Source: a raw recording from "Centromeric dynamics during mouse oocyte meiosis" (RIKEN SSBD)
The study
Confocal time-lapses of mouse oocytes in meiosis, concerning SUMO, PIAS ligases, Sgo2 and PP2A at centromeres, and centromeric cohesion. Other recordings use CENP-C fused to PIAS1 or to its dominant-negative C350S form, and some oocytes are Sgo2-/-.

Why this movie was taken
This oocyte is Sgo2+/+ and expresses mNeonGreen-CENP-C without PIAS1, so it is probably a comparison for the PIAS1 fusions (the record does not say so). It is one of two recordings in the session, probably consecutive parts. Nobody chose it for what it shows, and it may be uneventful. Left: fluorescence, maximum projection of 21 planes 1.2 µm apart; green is mNeonGreen-CENP-C (CENP-C targets kinetochores), magenta is H2B-mCherry (chromosomes). Right: transmitted light, middle plane only. Field 30 µm. 243 frames about 1.81 min apart, 0 to 437.5 min from the start of recording; the starting stage is not recorded. Six frames are missing and black. Jumps of the whole field are probably microscope re-centring. Depth is lost in the projection. Contrast is fixed per channel for this movie, and bleaching is uncorrected, so fading alone is not evidence of protein loss.

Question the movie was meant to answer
The record states none; a reasonable one is how, if at all, the chromosomes and the CENP-C signal change in arrangement and number over time in this oocyte.

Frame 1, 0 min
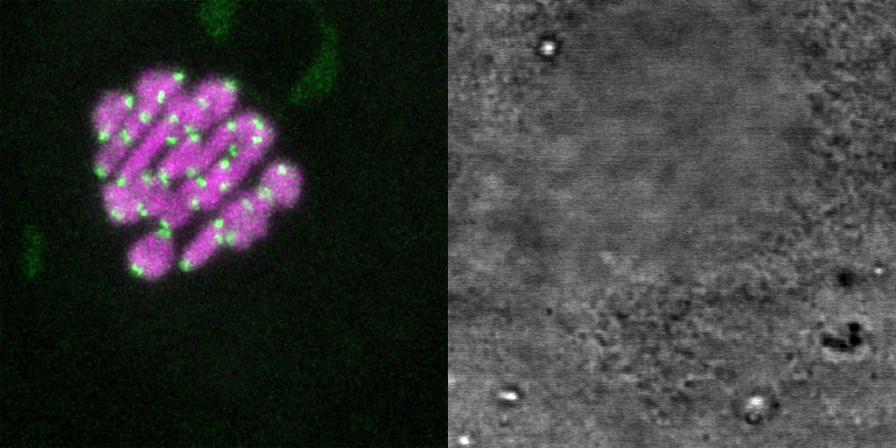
This is a mouse oocyte in meiosis. In meiosis I, its 40 replicated chromosomes are paired as 20 bivalents, held together by crossovers and by arm cohesion beyond them. The sister kinetochores of each homologue normally act as one unit, so the spindle pulls homologues, not sisters, to opposite poles. Separase then cleaves arm cohesin, while Sgo2 brings PP2A to centromeres and protects the cohesin there, keeping sisters joined until meiosis II. mNeonGreen-CENP-C reports the kinetochores and H2B-mCherry the chromatin. With Sgo2 intact and no PIAS1 fusion, this oocyte probably shows how centromeres behave when that protection is undisturbed.

The oocyte appears to be in late prometaphase or metaphase I. Its chromosomes are fully condensed, and many are elongated bodies lying parallel, with CENP-C concentrated at or near their ends and chromatin between, as expected of bivalents under tension from both poles. Some CENP-C signals are double, probably sister kinetochores just resolved. The bivalents share an axis but form no narrow plate, because either alignment is unfinished or the plate is seen obliquely. They sit in a smooth, granule-poor zone, probably the spindle excluding organelles. Diffuse, chromatin-free CENP-C-channel patches lie about 11-12 µm off both ends of the bivalent axis, where the spindle poles should be. No homologues have visibly separated; projection overlap prevents an exact kinetochore count.

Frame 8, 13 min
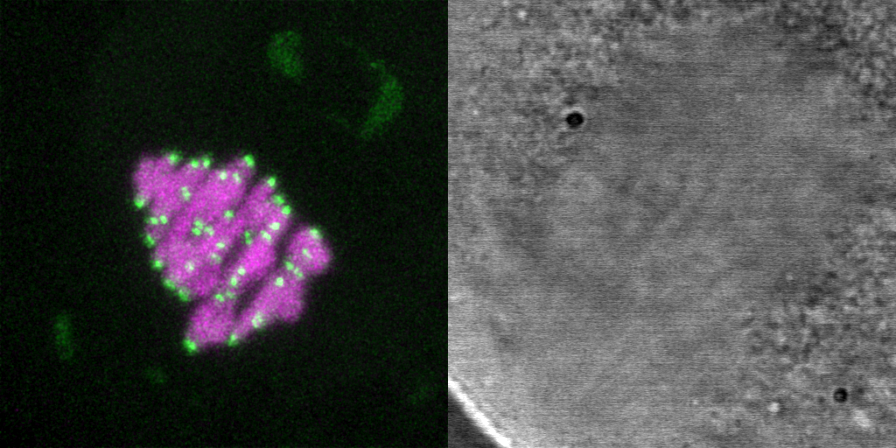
The spindle is probably rolling, bringing its bivalents into profile. From about 7 min, CENP-C signals increasingly line the two pole-facing sides of the chromosome group, many at the very tips of the chromatin or just beyond it, whereas at the start they were more scattered. Bivalents attached end-on to opposite poles look like this from the side: each homologue's kinetochores lead poleward while chiasmata and arm cohesin resist, stretching the bivalent.

The group narrows along the bivalent axis, from about 14 to 12 µm by 13 min, while its other dimension stays near 15-16 µm. That is how a disc of bivalents looks as it turns toward edge-on. Late congression would also tighten the group, and some of the outlying bivalent's closing up may be that, so the two cannot be fully separated in a projection.

The chromatin-free CENP-C-channel patches stay off both ends of the bivalent axis, so they are probably part of, or carried by, the spindle poles. No gap opens across the middle, so this is not anaphase I. The oocyte's edge comes into view, but the background moves too, so it does not show spindle migration.

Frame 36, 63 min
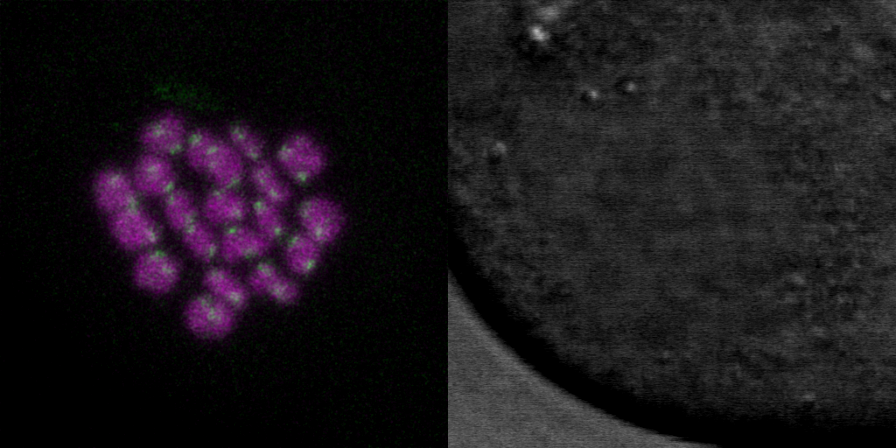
The oocyte is in a well-aligned metaphase I, and its chromosome plate turns to face us. At 22-24 min the bivalents form a narrow plate seen from the side, about 16 by 9.5 µm, with CENP-C at the tips on both pole-facing sides. By 29 min the plate is tilting, and by 38 min the bivalents appear as about 20 separate compact bodies across a group about 17 by 15 µm, most with CENP-C spots at two places. Because the long dimension hardly changes while the short one shrinks and then widens, the earlier narrowing was probably the first half of this same roll more than late congression.

That count fits 20 intact bivalents seen nearly along the spindle axis. Their rounder outlines probably reflect foreshortening, not lost tension. Either the spindle rotated or the entire oocyte rolled; the moving cytoplasm leaves both possible. In this view homologues parting would lie over one another, so early anaphase would be hard to detect, but nothing here suggests it.

From 38 to 63 min the bivalents only shift slightly among neighbours. Both fluorophores dim gradually from about 50 min, and the transmitted light is dim too by 63 min, so this is not evidence of CENP-C loss.

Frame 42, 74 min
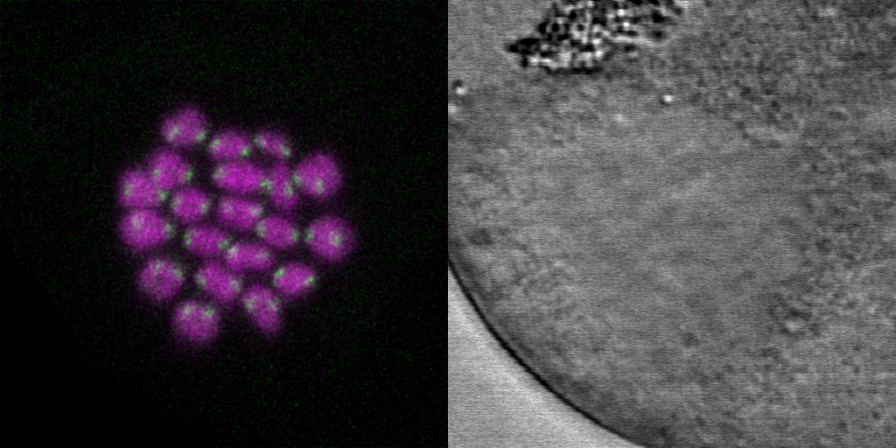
The oocyte holds metaphase I, and its spindle probably tilts a little further as a unit. I can now count 20 chromatin bodies, which strengthens the reading of 20 intact bivalents. Most still carry CENP-C at two places, as expected if crossovers and arm cohesion are still joining the homologues.

Between 63 and 74 min many inner bivalents swing in the same direction, so that more of their CENP-C pairs lie along one common axis. The group as a whole turns much less and its outer members keep their places, so a change in the direction of spindle tilt explains this better than rotation in the plane of view. Two overlapping bivalents near one edge also come apart into distinct bodies by 71 min, which is parallax between neighbours rather than homologue separation.

Transmitted light and chromatin signal recover together, supporting an optical cause for the earlier dimming. Nothing marks anaphase onset, although separation along the line of sight would be hard to detect.

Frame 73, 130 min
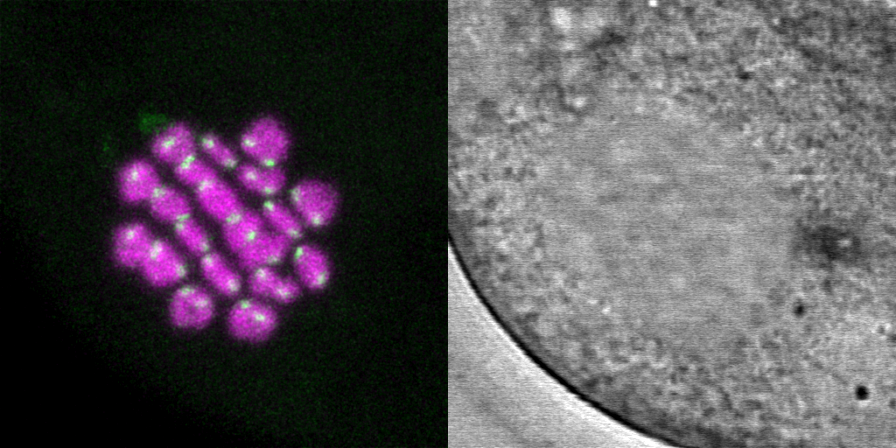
The oocyte is still in metaphase I after 130 min, its homologues joined while the spindle changes its tilt. The bivalents at 130 min still resolve into about 20 bodies, though some overlap, and most keep CENP-C at two places. Separase has therefore probably not yet cleaved arm cohesin, whether because the checkpoint still restrains APC/C or because APC/C activity has not risen enough.

Between 83 and 101 min the inner bivalents foreshorten, then lengthen along a new, oblique axis with CENP-C at their ends, while the outer ones roughly keep their places. As before, this fits a changing tilt better than sister or homologue separation. Transmitted detail changes around 92 min, so the whole oocyte may have rolled or shifted depth.

A diffuse CENP-C-channel patch without chromatin reappears beside the group by 101 min and persists. Similar patches were present from the start until about 65 min and were missing at 81-95 min, even after the signal had recovered. By 118-130 min the patch lies 8-9 µm from the group's centre, roughly along the bivalent axis, where a spindle pole would be. It may be spindle-pole material brought back into view by the tilt, although an aggregate is possible; it is not kinetochores.

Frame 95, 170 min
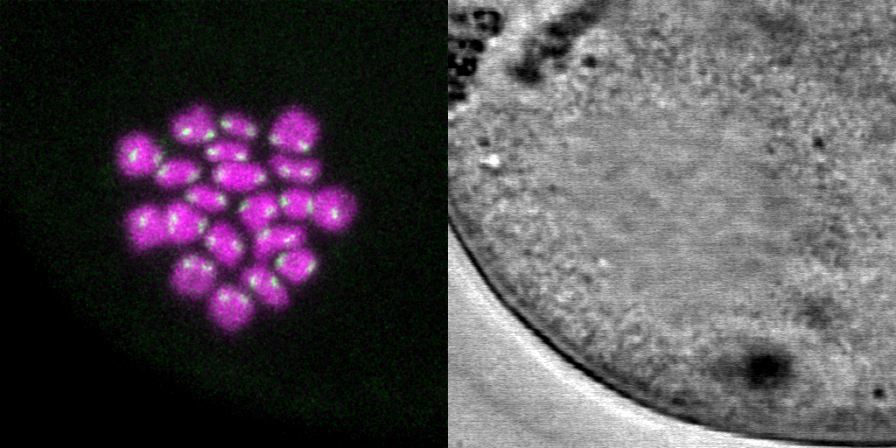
The oocyte is still holding metaphase I, its homologues joined, after nearly three hours of recording. At 170 min I can again count 20 chromatin bodies, most with CENP-C at two places. Many inner bivalents are oblique enough to show chromatin continuous between those CENP-C signals, which argues against hidden homologue separation along the line of sight.

The spindle keeps changing its tilt, gradually rather than in a jump. The crowded central file of bivalents opens from about 143 min into distinct, shorter bodies, and between 157 and 170 min many inner bivalents swing to a new common direction while their outer neighbours roughly keep their places. As before, parallax explains this better than chromosomes leaving the plate. Transmitted landmarks and the oocyte's edge also shift, so rolling of the whole oocyte probably contributes.

The diffuse CENP-C-channel patch fades from about 150 min while kinetochore signals persist, supporting its reading as non-kinetochore material, probably drifting out of the imaged volume.

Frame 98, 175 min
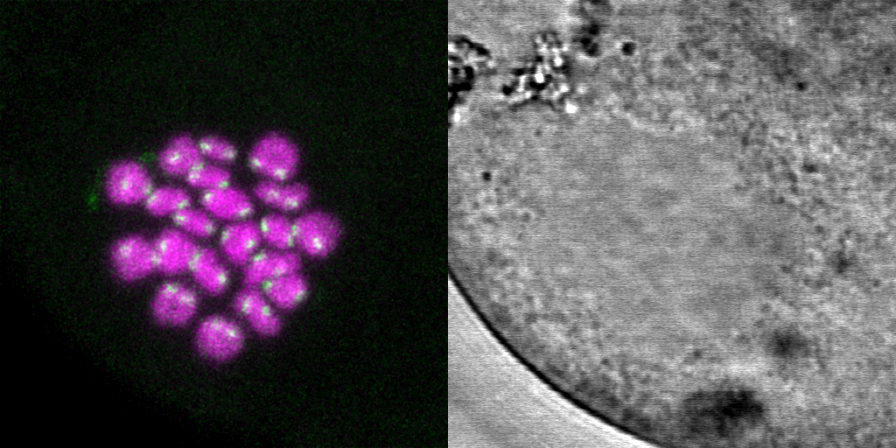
The oocyte is still holding metaphase I, with its homologues joined while spindle orientation keeps drifting. I can again count 20 chromatin bodies at 175 min, most with CENP-C at two places and chromatin continuous between them, so arm cohesin is probably still intact.

The inner bivalents continue the coordinated swing noted earlier, most of it by 172 min, while the outer ones largely keep their places. Two inner neighbours overlap at 172 min and are distinct again by 175 min, each with its own CENP-C pair. They therefore crossed in projection rather than one bivalent splitting. The chromosomes, nearby cytoplasmic bodies and oocyte edge shift in broadly the same direction, so whole-oocyte movement or stage drift contributes, but neither alone explains the inner swing.

Faint CENP-C-channel patches without chromatin appear beside the group by 174 min. Whether they are the earlier material returning is unclear, but their lack of chromatin again argues against chromosome-bound kinetochores.

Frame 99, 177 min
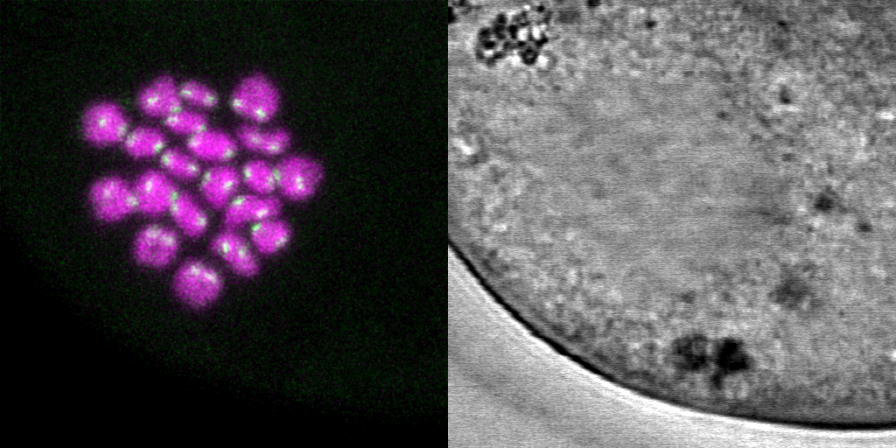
The oocyte is still holding metaphase I, and the spindle's tilt barely changes over these two minutes. All 20 bivalents keep their neighbours and nearly the same orientations, most with CENP-C at two places and chromatin continuous between them. The inner bivalents' swing has therefore paused, or is too slow to see in one interval, and nothing suggests loss of arm cohesion or homologue separation.

The chromosomes, the oocyte's edge and the dark cytoplasmic bodies all jump about 4 µm in roughly the same direction. This is probably microscope re-centring, so it is not evidence of spindle migration. The cytoplasmic bodies also look different in the transmitted plane, which suggests a small depth change as well.

The faint CENP-C-channel patches beside the group almost disappear while the kinetochore signals persist. They may have left the imaged volume, and this again separates them from chromosome-bound CENP-C.

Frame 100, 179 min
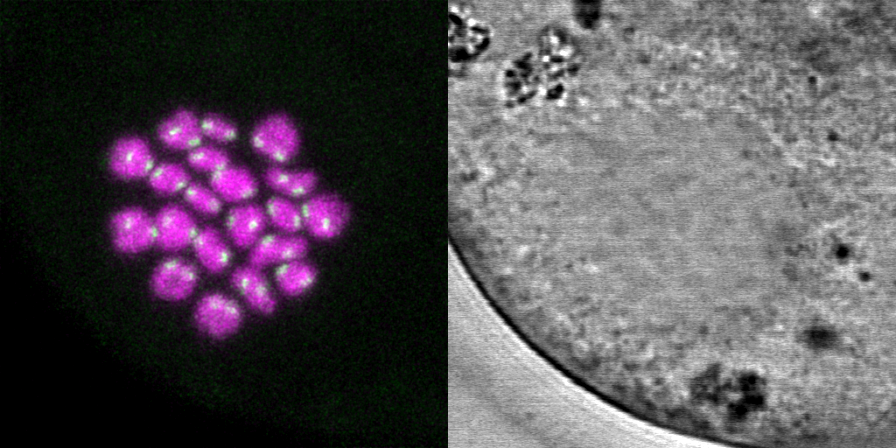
The oocyte is still holding metaphase I, with no sign that separase has begun to cleave arm cohesin. All 20 bivalents can be matched one-to-one with the previous frame, most still carrying CENP-C at two places with chromatin between them. Their neighbours and axes are almost unchanged, so the spindle is holding them in a stable arrangement and its tilt has again changed little. Slight differences in spacing and in how sharply individual CENP-C pairs resolve are too small to count as stretching or loss of cohesion.

The chromosomes shift about 2.7 µm together, and the oocyte's edge and nearby cytoplasmic bodies move with them. This brings the bivalents back to the middle of the field, as microscope re-centring would, so it is not spindle migration. Some cytoplasmic bodies change appearance or come into view in the transmitted plane, so a small depth change or organelle movement probably contributes too.

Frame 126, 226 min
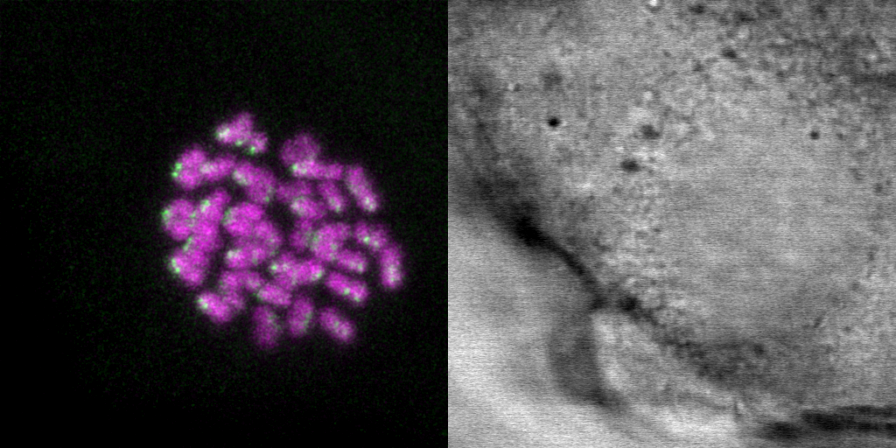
The oocyte has very probably entered anaphase I: homologues begin to part at about 221-222 min. At 221 min the bivalents are still continuous bodies in rows along one axis, after the spindle's gradual tilt. By 222 min they are breaking into smaller chromatin bodies, and by 226 min there are well over 20, too overlapped for an exact count but approaching the 40 expected of separated homologues. A change of view alone would not make so many smaller bodies.

APC/C has probably released separase, which cleaves arm cohesin. Several bodies retain closely paired CENP-C spots, consistent with Sgo2-protected sister centromeres, and those at one side carry CENP-C on their outer edge, as if led poleward. The two sets still overlap in projection. A faint CENP-C signal also begins to rise along the chromatin itself, roughly doubling relative to H2B by 226 min, so some CENP-C is probably binding outside the centromeres.

The cortex becomes irregular, but the whole field also shifts, so polar body extrusion cannot be claimed. At 202 min, chromatin-free CENP-C-channel patches flank the group roughly along the bivalent axis, so they may be spindle-pole material rather than drifting debris.

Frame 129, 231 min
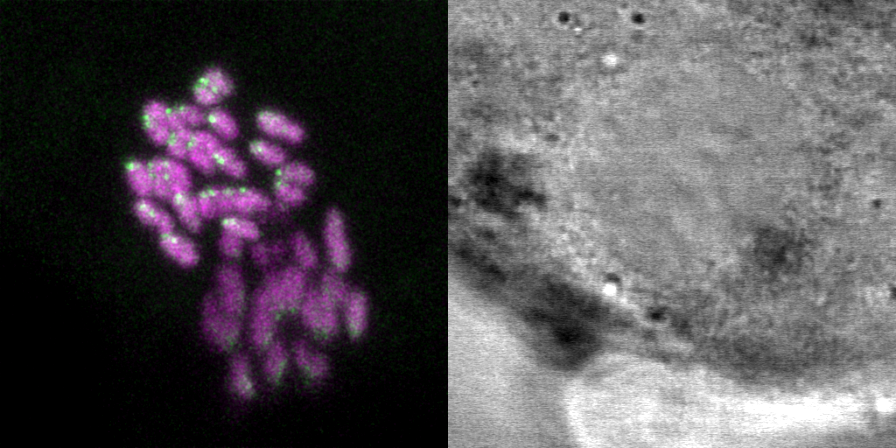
The oocyte is now clearly in anaphase I: the spindle is pulling the homologues apart as two sets, which confirms the earlier reading. The sets overlap until 228 min, then slide apart, mostly from 230 min, and the whole group lengthens by roughly 5 µm in projection, from about 18 to 23 µm. Some of that lengthening may be the spindle tilting into view. They still touch or overlap near the middle, so segregation is incomplete.

In the sharper set, CENP-C sits mostly at the ends facing away from the other set, with arms trailing. Mouse centromeres lie near chromosome ends, so this is what kinetochores leading poleward should produce. In the other set, CENP-C is fainter but several spots also lie on its far side. That set's chromatin is dimmer too, so it is probably deeper rather than losing CENP-C. Along the chromosomes of both sets, CENP-C signal between the spots keeps rising relative to H2B.

Several bodies keep two close CENP-C spots, consistent with sisters held by Sgo2-protected centromeric cohesin. No polar body is identifiable yet.

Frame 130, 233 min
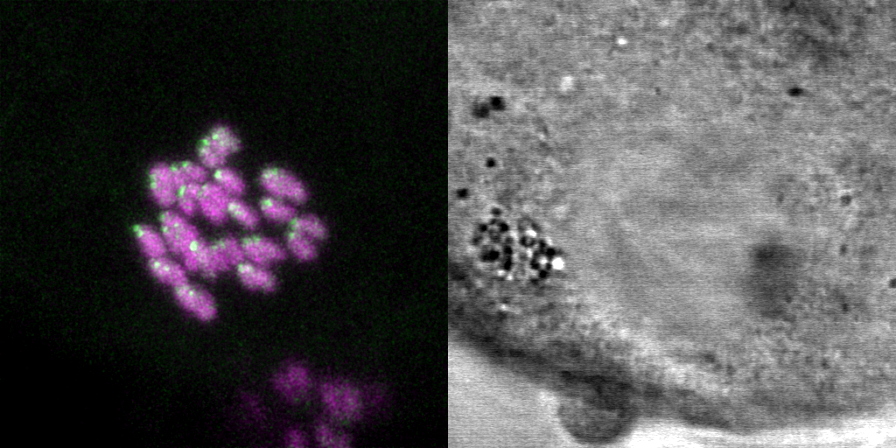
The homologues have now moved far enough apart for anaphase I to leave two separate sets, with about 3 µm of chromatin-free space between them in projection. The spindle is carrying the far set toward the oocyte's edge, so it may be bound for the polar body. That set is dimmer and partly cropped, and the transmitted plane has changed depth. Some of its chromosomes may have left the imaged volume and exaggerated the gap, and its missing CENP-C signal is not evidence of loss.

The near set keeps almost the same arrangement and resolves into roughly 18 bodies, close to the 20 expected. Most carry CENP-C toward the side facing away from the other set, often as a close pair. One is V-shaped, with two CENP-C spots near its closed side and its arms spread, as expected if separase removed arm cohesin while Sgo2-PP2A protected the centromere.

A small bulge at the oocyte's edge contains no visible chromatin, so I would not call it a polar body.

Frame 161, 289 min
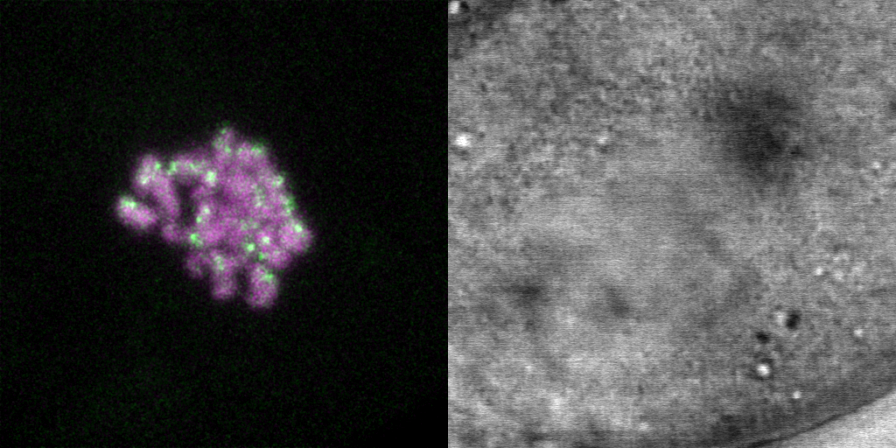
The oocyte has probably finished anaphase I and is passing through telophase I toward prometaphase II. Its chromosomes stay condensed, with no visible nucleus, as expected when mouse oocytes go straight from one division to the next without S phase.

CENP-C now spreads over the whole chromatin, not only the kinetochores: relative to H2B this signal rises to four or five times its metaphase I level, peaking at about 265-285 min and still high at 289 min, while H2B does not brighten. Bleaching, depth or H2B bleed-through cannot produce that. Another oocyte from this session does the same after its own anaphase I. A fall in Cdk1 activity between the divisions could loosen CENP-C's preference for centromeres, but that is a guess.

The retained set closes most gaps between neighbours by about 239-248 min and then stays about 13-14 µm long. By 271 min CENP-C spots lie across the group instead of mostly on one poleward side, so the anaphase order has been lost. By 289 min the chromosomes are rearranged around an off-centre gap. A meiosis II spindle forming could do this, but a tilting group would look similar. No single chromatids scatter away, consistent with Sgo2-protected sister cohesion.

The other set leaves view by 237 min. It was probably the polar-body set, but extrusion itself is not seen.

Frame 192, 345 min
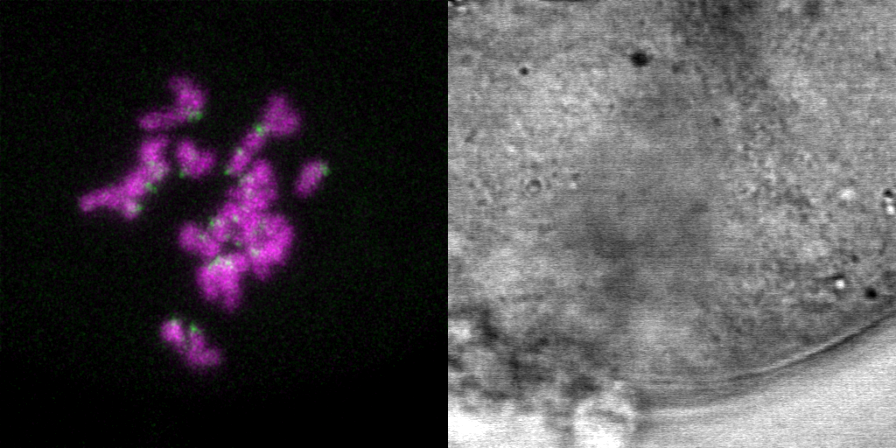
The retained chromosomes stop behaving as one mass and spread through the cytoplasm, probably as prometaphase II gets under way. At 298-307 min they form a crescent around the chromatin-free gap. By 320 min it is breaking into clumps, and by 335 min the chromosomes span about 21 µm, up from about 14 µm at 289 min. They stay spread at 345 min, though some regather. Tilt cannot create such separation, so the chromosomes are really moving, perhaps on a still-disorganised meiosis II spindle. Another oocyte from this session forms a similar ring and crescent and then starts to spread, about as long after its anaphase I, so this is probably a normal step. No plate has formed.

As they spread, the chromatin-wide CENP-C signal drops to about a third between 307 and 335 min, leaving discrete kinetochore spots, while H2B falls only slightly. That is too selective for bleaching or depth, so CENP-C probably leaves the arms. Renewed Cdk1 activity on entry into meiosis II could cause it, but was not measured. The spots dim too, so some loss there is possible.

Several freed chromosomes at 336 min are V-shaped, with CENP-C near the closed end and arms splayed. That is what Sgo2-PP2A protection should leave: sisters joined at the centromere after separase cleared the arms. The small isolated body at 345 min could be a single chromatid or a dyad seen edge-on. A rounded bulge at the oocyte's edge shows no chromatin.

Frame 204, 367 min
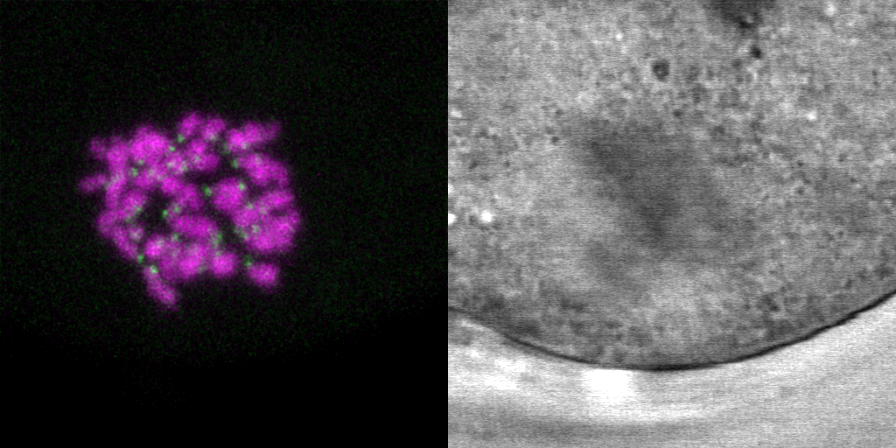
The retained chromosomes are gathering again, which supports prometaphase II congression: a meiosis II spindle is probably capturing kinetochores and drawing the chromosomes together. The groups that were scattered over about 20 µm converge, mostly between 349 and 360 min, and by 367 min form a rounded array about 14 µm across. At 360-363 min the chromosomes ring a gap, which inner ones partly fill by 367 min. Many CENP-C spots face inward while peripheral arms point outward, as expected if microtubules hold kinetochores and arms are pushed out. This could be a belt or early plate seen along the spindle axis, but projection hides its thickness.

A straggler near the cortex is drawn in with CENP-C leading. At 345 min it is one splayed body with two CENP-C spots; by 353 min it has opened into two bodies whose spots face each other nearly 2 µm apart. One half then dims and is lost at 356 min, perhaps leaving the imaged volume, and at 360 min the straggler shows two close spots. These could be sisters of one dyad stretched at the centromere or two neighbouring dyads. Elsewhere nothing clearly shows loss of centromeric cohesion.

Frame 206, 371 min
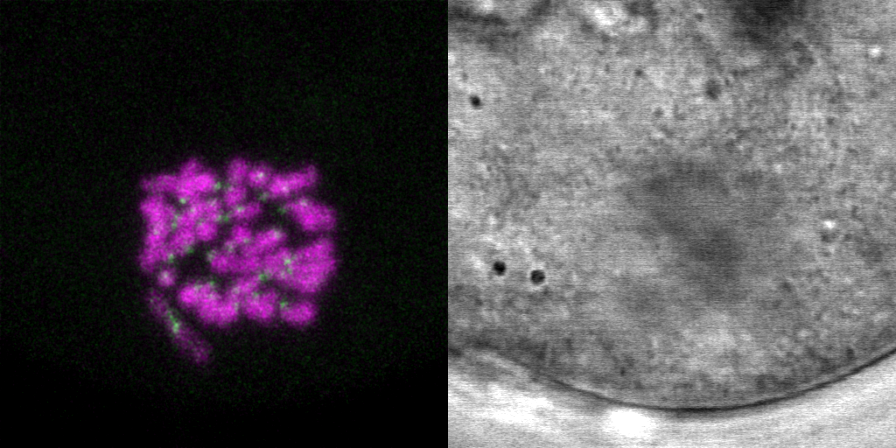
The oocyte remains in what is probably prometaphase II, its chromosomes still arranged around a gap while one at the edge opens out. The main array narrows slightly, from about 14-15 to 13 µm, and stays much the same distance from the oocyte's edge, so the field movement is not spindle migration. Many peripheral arms still point outward with CENP-C on their inner side, but no side-on plate has formed.

At 367-369 min, two CENP-C spots face each other between the array's edge and an outlying rod. By 371 min a thin body about 6 µm long occupies that place, with CENP-C near its middle and chromatin on both sides. This could be one dyad with its arms splayed flat, its sisters still joined by Sgo2-protected cohesin, but two chromatids meeting end to end would look similar. Its chromatin is dim and its CENP-C streaked; movement during the z-stack could exaggerate its length, so I would not call it sister separation.

